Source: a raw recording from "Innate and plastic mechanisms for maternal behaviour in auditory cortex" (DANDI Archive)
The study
Mouse pups away from the nest emit ultrasonic distress calls, and virgin females can learn to retrieve them while co-housed with a mother and litter. The authors imaged calcium in excitatory or inhibitory neurons of the auditory cortex of female mice during pure tones, pup calls, or calls morphed in tempo, to ask what is innate and what changes with experience and oxytocin.

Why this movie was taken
It is one of many recordings from females at different stages and was not chosen for what it shows, so it may be uneventful. This C57BL/6 virgin was co-housed while slowed pup calls were played and imaged in vivo 24 h after she first retrieved pups. Pup calls with changed inter-syllable intervals were played during the recording; sound times are not stored. One grey panel shows a calcium indicator (type not recorded) in excitatory neurons; a cell brightens as calcium rises with firing. It is a 58.62 s excerpt (raw frames 486-719 of 1220; 3.9 frames per second), with a 5-frame (1.3 s) running mean that blurs fast changes, light smoothing and fixed contrast. Motion and bleaching are not corrected. Fine flicker is photon noise. Scale and orientation are unknown.

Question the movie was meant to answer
Which excitatory neurons, if any, change in brightness while morphed pup calls are played, and when?

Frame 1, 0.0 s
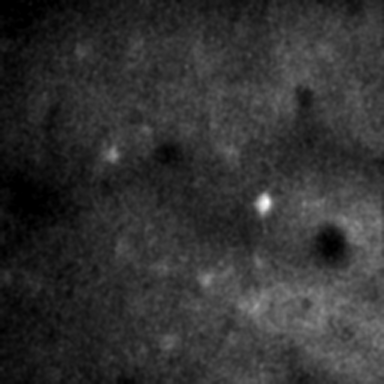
These are excitatory neurons of the auditory cortex in a virgin female that began retrieving pups a day earlier. Such cells receive sound-driven input from the thalamus and from one another, while local inhibition limits when they fire. Spikes open voltage-gated calcium channels, and the indicator reports the resulting calcium rise, which outlasts the spikes, so it shows bouts of firing rather than individual spikes. Pup calls are trains of syllables, and changing the gaps between them asks whether these neurons respond only near the natural tempo or more broadly. In other co-housed virgins, auditory-cortex responses to pup calls grew until retrieval began and were lower 24 h later, and oxytocin promotes this plasticity (PMC8387235). Whether the slowed calls this female heard shifted her tempo tuning cannot be read from one recording.

At the start, most of the population appears quiet or only weakly labelled: a few somata stand faintly above a diffuse haze, probably neuropil, the mesh of labelled axons and dendrites. One compact soma is far brighter, with a faint thin process, probably a neurite, leaving it. It may be firing, or may simply hold much indicator or chronically high calcium; a single frame cannot separate these. The round dark gap near it and other dark patches are probably blood vessels, which lack indicator or shadow the tissue below. Only brightening followed by decay would indicate activity, and without sound times its link to calls would remain open.

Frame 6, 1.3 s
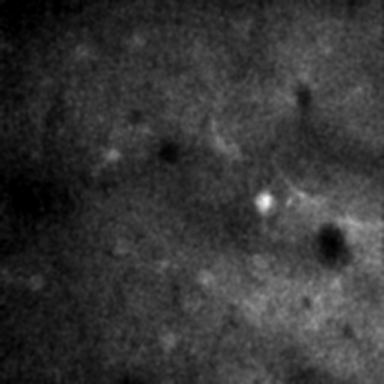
The brain has probably shifted slightly in depth, bringing different parts of these neurons into the imaged plane, so this interval gives no clear evidence of new firing. From about 0.8 s, thin branching processes, probably dendrites or axons, emerge between the bright soma and the large vessel and along the vessel's edge, and an elongated structure sharpens farther away. A calcium rise spreading through dendrites could look similar. However, the bright soma becomes rounder while the neurite below it fades, the vessel gaps change outline, and a small new dark gap appears. Vessels contain no indicator, so firing would not reshape them, whereas tissue movement from breathing or posture would. The averaging could make a quick shift look gradual.

The bright soma stays bright without a clear rise and decay, which favours high indicator content or chronically high calcium, though sustained firing remains possible. A few faint somata become clearer elsewhere, but the shift could explain these too.

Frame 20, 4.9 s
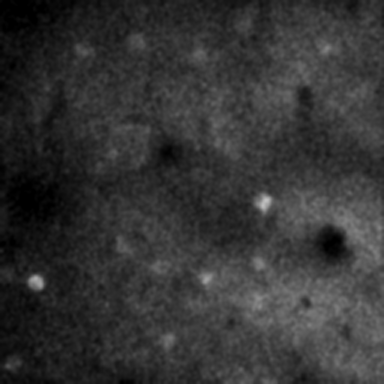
Several excitatory neurons have probably fired short, staggered bursts, the strongest at the far side of the field, across from the large vessel. That soma, faint through 3.6 s, is clearly bright by 4.4 s and brighter still at 4.9 s. It keeps its position and round outline, which fits spikes opening calcium channels in that cell better than tissue movement. The averaging smears the onset, and decay has yet to be seen.

Two somata between this cell and the large vessel brighten more weakly and earlier. One more than doubles by 3.6 s and has mostly faded by 4.4 s, a brief bout. Its neighbour nearer the large vessel roughly doubles between 2.8 and 4.1 s and is only starting to decline by 4.9 s. Different onsets and decays in neighbouring cells fit separate spiking better than one shared shift. Firing is sparse rather than population-wide, and none of it can be tied to a call.

The plane may still be shifting slightly: the branches beside the vessel fade by about 2.6 s and the elongated structure later. The persistently bright soma dims smoothly by about 30% from 2.6 s with little change in its size, so calcium clearance is at least as likely as movement.

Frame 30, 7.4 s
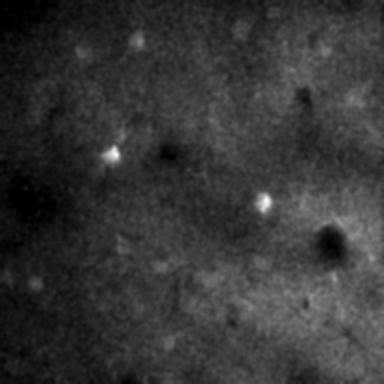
Firing appears to pass from one excitatory neuron to others rather than recruiting the population together. The far-side neuron dims steadily after 4.9 s and is faint by about 6.7 s without moving. This is the missing decay, as pumps and buffers clear calcium once spiking slows, and it strengthens the case for a burst.

As it fades, a neuron beside the central dark gap, barely visible at 5.6 s, brightens by 6.1 s, is strong by 6.7 s and stays bright at 7.4 s. A short process next to it, probably its dendrite, also becomes faintly visible, as spike-driven calcium entry there would produce. A neuron nearer the field's edge starts slightly earlier, from about 4.9 s, brightens modestly to a peak near 6.1 s and then slowly weakens.

The persistently bright soma dims to about half its earlier brightness by 6.4 s, then nearly doubles by 7.4 s while the nearby large vessel changes little. Renewed firing is now more plausible than the fixed brightness favoured earlier, although a small depth shift could contribute. This staggered order need not mean these cells drive one another, and no link to calls can be made.

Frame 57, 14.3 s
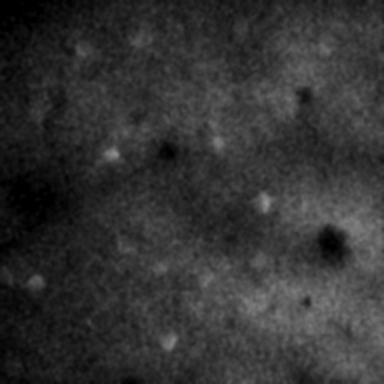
The two most active neurons are winding down while the far-side neuron fires a second burst. The long-bright soma near the large vessel stays at its peak from about 8 to 10 s, then dims steadily to less than half of that by 14.3 s, in place and with the vessel largely unchanged. This is probably calcium clearing after prolonged firing, so fixed high indicator content no longer explains its brightness. The neuron beside the central gap dips at 8.7 s, recovers by about 10 s, then declines too, suggesting repeated bouts.

The far-side neuron that burst at 4.9 s, faint again by 10 s, starts to rise at 10.8 s, regains almost its first peak by 12.0 s and is fading by 13.3 s. Its rim outshines its centre, as expected if the indicator is kept out of the nucleus. A second rise of similar size at the same place makes spiking in that cell much likelier than a chance depth shift. A neuron across the central gap rises weakly to 13.3 s.

Thin neurites visible at 8.7-9.7 s soon fade, so another depth shift may contribute to the weaker changes. Firing remains sparse and staggered, with no demonstrable link to calls.

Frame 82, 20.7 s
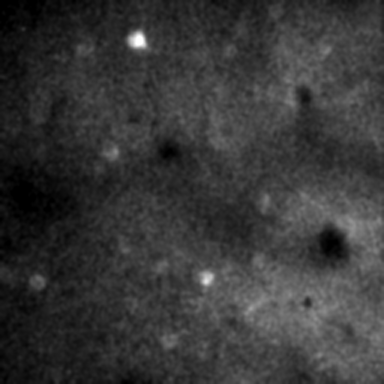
Activity has moved to two excitatory neurons that had fired only weakly before, while the earlier leaders return toward baseline. The neuron near the field's edge, beyond the central gap from the large vessel, is the one that brightened modestly near 6 s. It is faint until 15.6 s, rises steeply by 16.4 s and is among the brightest cells seen so far from 17.4 to 20.7 s. The far-side neuron dimmed within about two seconds of its peak, so this plateau suggests continued or repeated spiking that outpaces calcium clearance, although display saturation could hide a slow decay. A second soma, on the large vessel's side of the field, brightened weakly near 4 s. It is faint through 18.7 s, climbs abruptly to 20.0 s and holds close to its peak through 20.7 s, so its decay has yet to be seen. The far-side neuron begins a third, weaker rise from about 19.7 s.

The long-bright soma and the one beside the central gap keep fading overall. Vessel gaps stay largely in place, so movement cannot explain both strong rises, though it may account for thin neurites appearing near the large vessel at 19.7 s. The onsets, about three seconds apart, show no common trigger and cannot be matched to calls.

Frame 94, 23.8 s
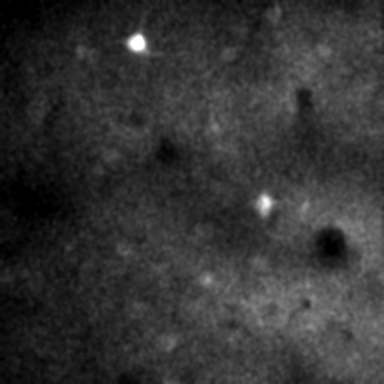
The excitatory neuron near the large vessel, which fired its last clear bout at about 7-10 s and had faded by 20.7 s, has probably begun a new one. Its soma stays faint through 21.8 s, rises from 22.3 s and is bright by 23.3-23.8 s, at the same place. This supports the earlier view that its dimming was calcium clearance, leaving the cell able to fire again.

The neuron near the field's edge has not decayed. It remains at display maximum, and thin processes, probably dendrites, become visible around its soma, as would happen if sustained spiking raised calcium there too. The soma that flared at 19.7 s fades to faint by 22.8 s, the decay expected after a short burst. The far-side neuron's weak third rise peaks near 21.2 s and is gone by about 23 s.

Thin neurites come and go near the vessel between 22.3 and 23.3 s, through local calcium entry, a small depth shift or both. Such a shift can hardly explain the fourfold rise in the soma, because weak, steady somata elsewhere and the large vessel change little. The other recently active somata are fading as this one rises, so activity still looks sparse.

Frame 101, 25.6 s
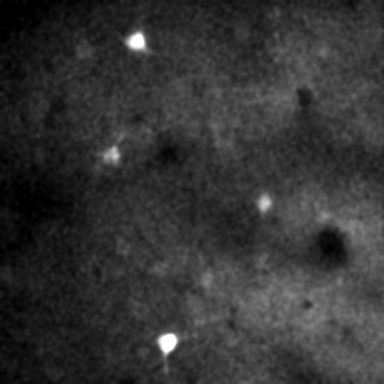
A previously quiet excitatory neuron at the field's edge, on the opposite side from the long-plateau cell, has probably fired a strong burst. Its soma is a faint ring through 24.3 s, brighter by 24.6 s, near display maximum by 25.1 s and filled in by 25.3 s. The rim leads, as expected if the indicator is largely outside the nucleus; the later filling probably reflects display saturation. A process leaving the soma, probably a dendrite, becomes visible too, consistent with calcium entering there during spiking.

The neuron beside the central gap, which fired at 6-10 s, begins a new bout. It is near the haze at 24.6 s, emerges by 25.1 s and is about five times brighter above its surroundings by 25.6 s, with the same short process beside it. This repeat at one place favours renewed spiking over a depth shift. The two onsets are perhaps half a second apart, closer than most earlier pairs, so shared input is possible, but averaging blurs their order and no call time is known.

The neuron near the large vessel dims slightly, suggesting its new bout is easing, while the plateau cell stays saturated.

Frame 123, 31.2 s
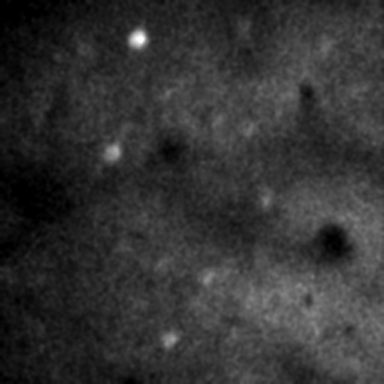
Most of the active excitatory neurons are now winding down, and only one weak new bout appears. The edge neuron that burst at 25 s leaves saturation and dims steadily to faint by 31.2 s. Its dendrite fades from view by about 27.4 s, earlier than the soma, plausibly because thin processes clear calcium faster, though a weak signal there also drops below the haze sooner. The far-side neuron faded within about two seconds, so this longer decline suggests a larger calcium load or tapering spiking. The neuron near the large vessel fades too, ending its second bout.

Between those two cells, the small soma that flared at 19.7 s rises again by 28.4 s, peaks near 29.2 s and weakens by 31.2 s, probably a brief, more modest burst. The neuron beside the central gap peaks at about 26.4 s, holds a slightly lower level until 28.7 s, then falls to half its peak by 30.5 s. A shoulder that long suggests tapering spiking rather than a single burst.

The plateau neuron stays saturated through 30.2 s and first dims clearly by 31.2 s. Somata and vessels shift together then and its outline rounds, so movement may explain that drop. No link to calls can be made.

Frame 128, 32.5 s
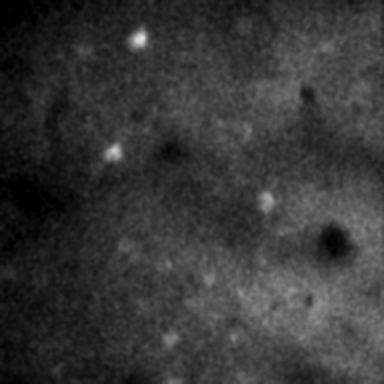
The excitatory neuron near the large vessel has probably started a third bout of firing, after about a second of little change. Its soma stays faint through 31.7 s, begins to emerge at 32.0 s, and by 32.5 s is clear and filled out at the same place. It is still rising, and the averaging probably smooths a sharper onset. The large vessel keeps its outline and nearby tissue does not brighten with the cell, so calcium entry during spikes fits better than movement. Its repeated bouts suggest recurrent drive, though whether that comes from calls or ongoing cortical activity cannot be told.

Elsewhere, calcium is still clearing: the edge neuron and the small soma that peaked near 29.4 s fade further. The plateau neuron stays bright but does not regain its former extent, so some true decline is plausible. The neuron beside the central gap brightens slightly from 31.5 s, but it and the plateau cell change outline, so a depth shift may contribute to both changes.

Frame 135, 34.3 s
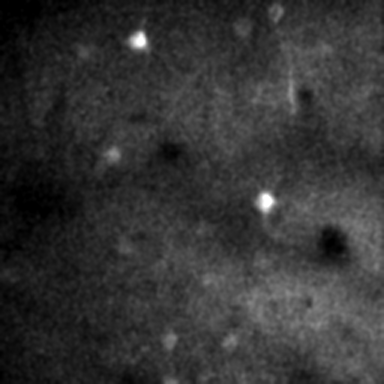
The third bout in the excitatory neuron near the large vessel has become strong. Its soma climbs steadily from 32.5 to 33.3 s while its surroundings hold nearly still, then stays near display maximum from 33.8 to 34.3 s. This probably reflects repeated spikes adding calcium faster than pumps remove it. The thin process below the soma also becomes clearer, perhaps through calcium entry there.

From about 33.5 s, a straight neurite lights up beside a smaller vessel together with a ring-like soma at the field's edge, and by 34.3 s the neurite points along a faint line toward that soma. It may be that cell's dendrite, so calcium entry in one weakly firing neuron could light both; a small depth shift could also bring both into view, and the two cannot yet be separated. A second, fainter soma closer to the plateau cell only begins to emerge at 34.0 s.

The plateau neuron regains brightness and a short process as the tissue settles back after its displacement, making movement a likelier cause of its earlier dimming than the true decline suggested at 32.5 s. The neuron beside the central gap fades through the interval, probably through calcium clearance with some help from movement.

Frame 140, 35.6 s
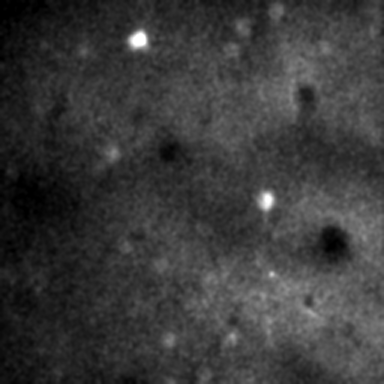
The brain has probably shifted in depth again, and no excitatory neuron shows a convincing new burst. From about 34.8 s, the straight neurite beside the smaller vessel fades while that vessel's dark gap lengthens. The ring-like soma at the field's edge blurs, and by 35.3-35.6 s a bright point and a short process, probably pieces of dendrite or axon crossing the plane, appear on the far side of the large vessel. Local calcium entry could light such pieces, but the simultaneous change in vessel shape favours movement.

The two most active neurons remain near display maximum. The plateau neuron rounds and loses its short process without dimming, so seeing its processes depends partly on depth, which weakens the 23.8 s inference of dendritic calcium. The neuron near the large vessel dims only slightly as its outline narrows. Its third bout may be easing, but the shift could explain that, as it could the further fading beside the central gap.

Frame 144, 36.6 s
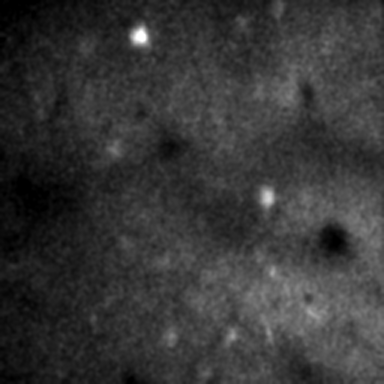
The third bout in the excitatory neuron near the large vessel is probably ending. Its soma dims at each step from 35.6 to 36.6 s, falling below display maximum while its outline changes only a little, and the thin process beneath it fades. Pumps and buffers clearing calcium as spiking slows would produce this steady decline, which strengthens the easing suspected at 35.6 s.

The brain is still moving, however. Somata and vessels drift together in one direction, the central gap blurs, the smaller vessel narrows, and a few weak somata at the field's edge fade with them. A thin neurite sharpens near the opposite edge as the bright point beyond the large vessel weakens, so these are probably depth effects, and depth may exaggerate the neuron's dimming too.

The plateau neuron moves with the tissue but stays saturated, so its calcium probably remains high. No new burst appears, and nothing can be tied to a call.

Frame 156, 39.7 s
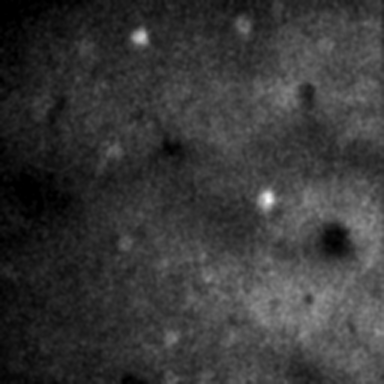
The plateau neuron is probably pausing in its long bout of firing, while the neuron near the large vessel starts a fourth. The plateau soma leaves display maximum by about 37.6 s and dims gradually through 39.7 s. It drifts with the tissue, then moves back without regaining brightness, which favours calcium clearance as spiking slows, although depth may not have returned too.

The neuron near the large vessel keeps dimming until about 38.1 s, to less than half its peak but still above its level before the third bout, so calcium has not fully cleared when it fires again. It edges up from 38.7 s, then brightens sharply to near display maximum at 39.7 s. Its outline rounds as it rises, so depth may contribute, but the large vessel changes little, and renewed spiking is more likely.

The thin neurites and a weak soma beyond that vessel fade by about 38 s, while a ring-like soma emerges near the plateau cell's edge of the field from 38.7 s. The smaller vessel's gap lengthens at the same time, so movement could explain the ring. No call link can be made.

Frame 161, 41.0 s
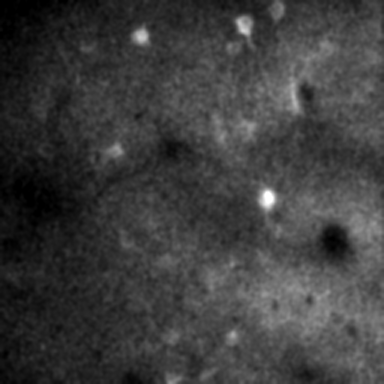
The excitatory neuron near the large vessel has strengthened its fourth bout of firing. Its soma fills to display maximum by about 40.4 s, mostly before the surrounding tissue changes, so repeated spiking explains the rise better than movement, and the rounding noted at 39.7 s now matters less. The plateau neuron dims a little further to 40.4 s, as continuing calcium clearance would produce, and is turning up again by 41.0 s.

From about 40.5 s, several cells and the neuropil between them brighten together in the part of the field around the smaller vessel. The straight neurite returns with the edge soma it points to, the ring-like soma nearer the plateau cell brightens strongly and shows a process, probably a dendrite, and a pair of somata beside the central gap start to rise. The ring-like soma stayed faint when the neurite first appeared at 33.8 s, so a returning plane alone would not explain its brightness now, and firing is likely. The tissue holds nearly the same sideways position, so joint activity is plausible, although a shift in depth could add to it as the vessel's gap shortens. No call link can be made.

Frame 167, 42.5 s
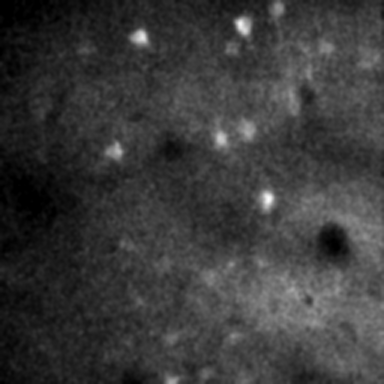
Several excitatory neurons and the neuropil around them have probably become active together, the broadest event so far, as the fourth bout near the large vessel eases. Between the central gap and the smaller vessel, two small somata already rising at 41.0 s are clear by 41.5 s; one is then compact and brighter, the other weaker. The ring-like soma peaks near 42.0 s, and the edge soma at the end of the straight neurite peaks at 41.7 s. The plateau neuron brightens by about a third to 42.0 s before slipping back, and the neuron on the other side of the central gap rises as well.

The diffuse neuropil brightens in every part of the field to a peak near 41.5 s, roughly a fifth above its level at 38 s, then falls while the tissue stays in place. Neuropil pools the activity of many axons and dendrites (PMC5519560), so shared input or a change in brain state is plausible. A depth shift may exaggerate the neurite and weak somata, but the small soma, the edge neuron and the far-side neuron do not brighten, so recruitment remains selective.

The neuron near the large vessel shrinks below its earlier saturated extent, probably as calcium starts clearing. No call link can be made.

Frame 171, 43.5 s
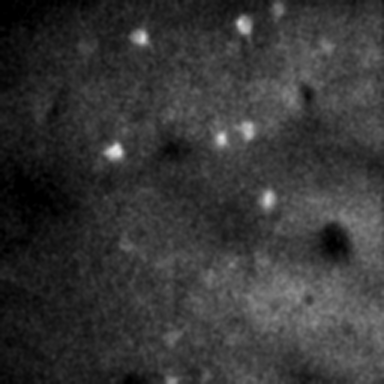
The excitatory neuron across the central gap from the large vessel, which fired near 7 and 26 s, has probably begun another bout, making the rise noted at 42.5 s more convincing. Its soma changes little from 42.0 to 42.5 s, then brightens and fills out to near display maximum by 43.5 s without moving. The pair on the other side of the gap both crest at about 43.3 s: the compact soma gains little, while its initially weaker neighbour gains more, so shared input with different strength or timing in each cell remains possible.

The neuron near the large vessel dims at each step while staying in place, as expected if its fourth bout is ending and calcium is being cleared. The ring-like neuron and the plateau neuron dim too, and the diffuse neuropil is returning toward its earlier level, so the broad activity of the previous seconds is subsiding as this cell peaks.

A depth shift may overlap these changes: the smaller vessel's gap sharpens as neurites beside it and a weak soma near the ring-like cell fade. It is unlikely to produce the strong new rise in one soma. No call link can be made.

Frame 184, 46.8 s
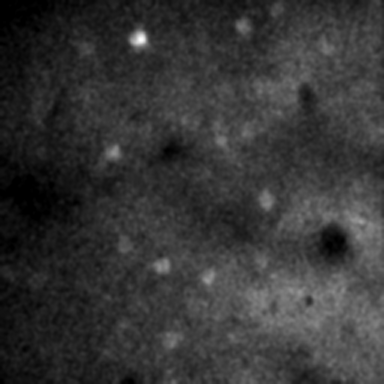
Several excitatory neurons are winding down together while the plateau neuron resumes firing and other cells take over. The pair beside the central gap, the cell across that gap, the ring-like neuron and the neuron near the large vessel all dim steadily from about 44 s, the pair nearly to the haze by 46.8 s. Calcium clearance after spiking probably explains this: each soma keeps its place and the large gaps change little. For the ring-like neuron, such a decay supports real firing over a returning plane.

The plateau neuron instead turns up from about 43.8 s and reaches display maximum by 45 s, easing by 46.8 s. It had slipped back between 42.0 and 43.5 s, so this is a fresh bout rather than a continuation of its smaller rise. A soma on the large vessel's side of the central gap, last seen to brighten at 3.6 s, appears by 45.1 s, peaks near 45.8 s and fades, a short burst. The small soma that flared at 19.7 s begins to emerge at 46.8 s.

Bright points beside the smaller vessel at 44.5-45.1 s could be active axonal or dendritic pieces, but that vessel's outline changes too, so movement may expose them. The shared decline could reflect waning common input, but no call time is known.

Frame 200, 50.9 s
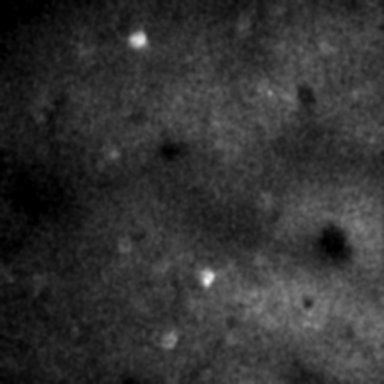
A single excitatory neuron has fired a strong burst while most recently active cells return toward baseline. Its small soma lies between the edge neuron that burst at 25 s and the neuron near the large vessel, and is probably the cell that burst at 19.7 s and fired modestly near 29 s. Apart from a weak rise near 47.4 s it stays dim through 48.9 s, then is bright by 49.7 s, peaks near display maximum at 50.2 s and eases slightly by 50.9 s.

A depth shift overlaps this: a small vessel gap blurs around 48.1-48.9 s, then sharpens as the soma brightens. Yet that gap was similarly sharp at 46.8 s while the soma was dim, so spike-driven calcium entry is much likelier than a returning plane.

The neuron near the large vessel, the cell across the central gap and the ring-like neuron keep fading, consistent with calcium clearance. The plateau neuron leaves display maximum and drops by about a quarter between 49.1 and 50.5 s, then starts to recover by 50.9 s. A fall and recovery this quick suggest its high calcium is maintained by continuing spikes rather than by a failure to clear it. The edge neuron's ring sharpens at 50.9 s, perhaps weak firing or depth. No call link can be made.

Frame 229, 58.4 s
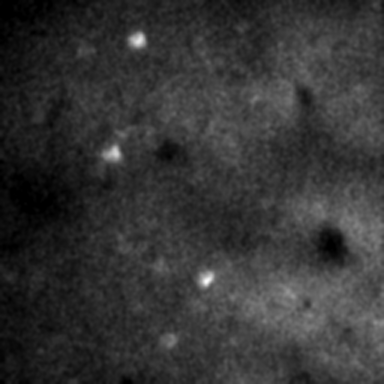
Three excitatory neurons fire in overlapping but differently timed bouts as the excerpt ends. The plateau neuron intensifies first: it returns to display maximum by 51.7 s and fills out by 52.2 s, then dims slowly from about 54.8 s. The dip near 50.5 s was therefore a lull rather than the end of its activity.

The small soma that peaked at 50.2 s falls to less than half by 53.0 s, the decay that was missing, and stays faintly visible. It rises again from about 55.3 s, pauses near 57.5 s and is bright by 58.4 s, as two closely spaced bursts would produce. The neuron across the central gap, which fired near 7, 26 and 43.5 s, is faint through 56.3 s, emerges at 57.1 s and is strong at 58.4 s. These somata keep their places and the large gaps change little, so renewed spiking and calcium entry fit better than movement. A thin process beside the third cell also appears, but similar faint patches showed there while its soma was dim, so depth may contribute.

The neuron near the large vessel shows no fifth bout, and the edge neuron's ring fades slightly, weakening the case for firing there. Firing thus stays mostly sparse, staggered and recurrent in a few cells, but without sound times it cannot be assigned to calls.

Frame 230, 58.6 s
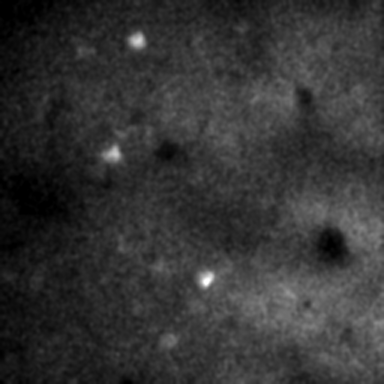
The same three excitatory neurons stay active in this last quarter second, and their recent trends continue. The small soma is still climbing, by roughly a tenth in one frame, so its newest burst has not peaked. The plateau neuron keeps dimming, as it has since about 57.6 s, probably because spiking has slowed and calcium is clearing. The neuron across the central gap changes little and may just have passed its peak. Neighbouring frames share most of their data, so single-frame steps are uncertain, but both larger changes extend a drift of several frames. The vessels and somata stay in place, so no new depth shift is evident.

The excerpt therefore stops with calcium still raised in these cells. The decay of the latest bouts in the small soma and the neuron across the gap is not seen, so their duration is unknown. Earlier rise and decay in both cells make their renewed firing likely, but whether any of the three cells is answering a call remains open.

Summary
Excitatory neurons of auditory cortex combine thalamic and local input, while inhibition limits their firing. Spikes admit calcium, and pumps and buffers then clear it over seconds, so rise and decay in a fixed soma mark bouts of firing. Here activity was mostly sparse, staggered and recurrent in the same cells. The neuron near the large vessel was bright at 0 s, fell by half to 6.4 s, rose again near 7, 22, 32 and 39 s, and was back in the haze at the end. The plateau neuron fired modestly near 6 s, rose strongly at 16 s and stayed high for most of the remaining time, with dips near 32, 40, 43 and 51 s. The neuron beside the central gap fired near 7, 26, 43.5 and 58 s, the far-side cell at 4.9 and 12 s and weakly at 21 s, an edge cell at about 25 s, and the small soma near 4, 20, 29, 50 and 56-58 s. At 40.5-43.5 s many cells and the diffuse neuropil brightened together, then declined by 46.8 s. Small shifts may have exposed or hidden some neurites and weak somata.

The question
This movie answers the question partly. It shows which neurons change and when, but not whether calls caused the changes. The clearest cases are the plateau neuron (faint at 0 s, bright at 20.7 s), the neuron near the large vessel (four rises with decay between), the neuron beside the central gap (four bouts), the small soma (bright at 20.7, 50 and 58.6 s, faint at 34.3 s), the two strong far-side bursts and the edge burst at 25 s. The ring-like neuron and the pair near the smaller vessel at 42 s also rose and decayed over seconds, which favours firing, though a depth shift may have added to it. Without sound times, neither call responses nor tempo preference can be judged.

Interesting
1. The neuron near the large vessel fired repeated bouts, with onsets separated by roughly 15, 10 and 7 s, then stopped. This could reflect repeated stimulation followed by adaptation, or spontaneous cycling. I am confident of the recurrence but not of any rhythm or cause. Aligning many trials to sound times, with silent controls, would test this.

2. The plateau neuron kept raised calcium for about 42 s but dipped and recovered within a second or two near 51 s, so repeated spiking explains it better than slow clearance. In another recording of this field from the same mouse, it fell back to baseline between bouts, which argues against permanently raised calcium in a damaged cell. I am confident of the elevation and fairly confident of repeated firing. Targeted electrical recording would test this; a check for indicator filling the nucleus matters too, because nucleus-filled neurons can behave abnormally (PMC9699699).

3. At 40.5-43.5 s, many but not all neurons and the neuropil in every part of the field brightened together. Neuropil pools the activity of many axons and dendrites (PMC5519560), so common input or a change in arousal is plausible, and the tissue held its sideways position. My confidence in joint activity is moderate, because depth was not monitored, and in its cause low. Multi-plane imaging with an inert reference label, pupil tracking and stored sound times would test this.

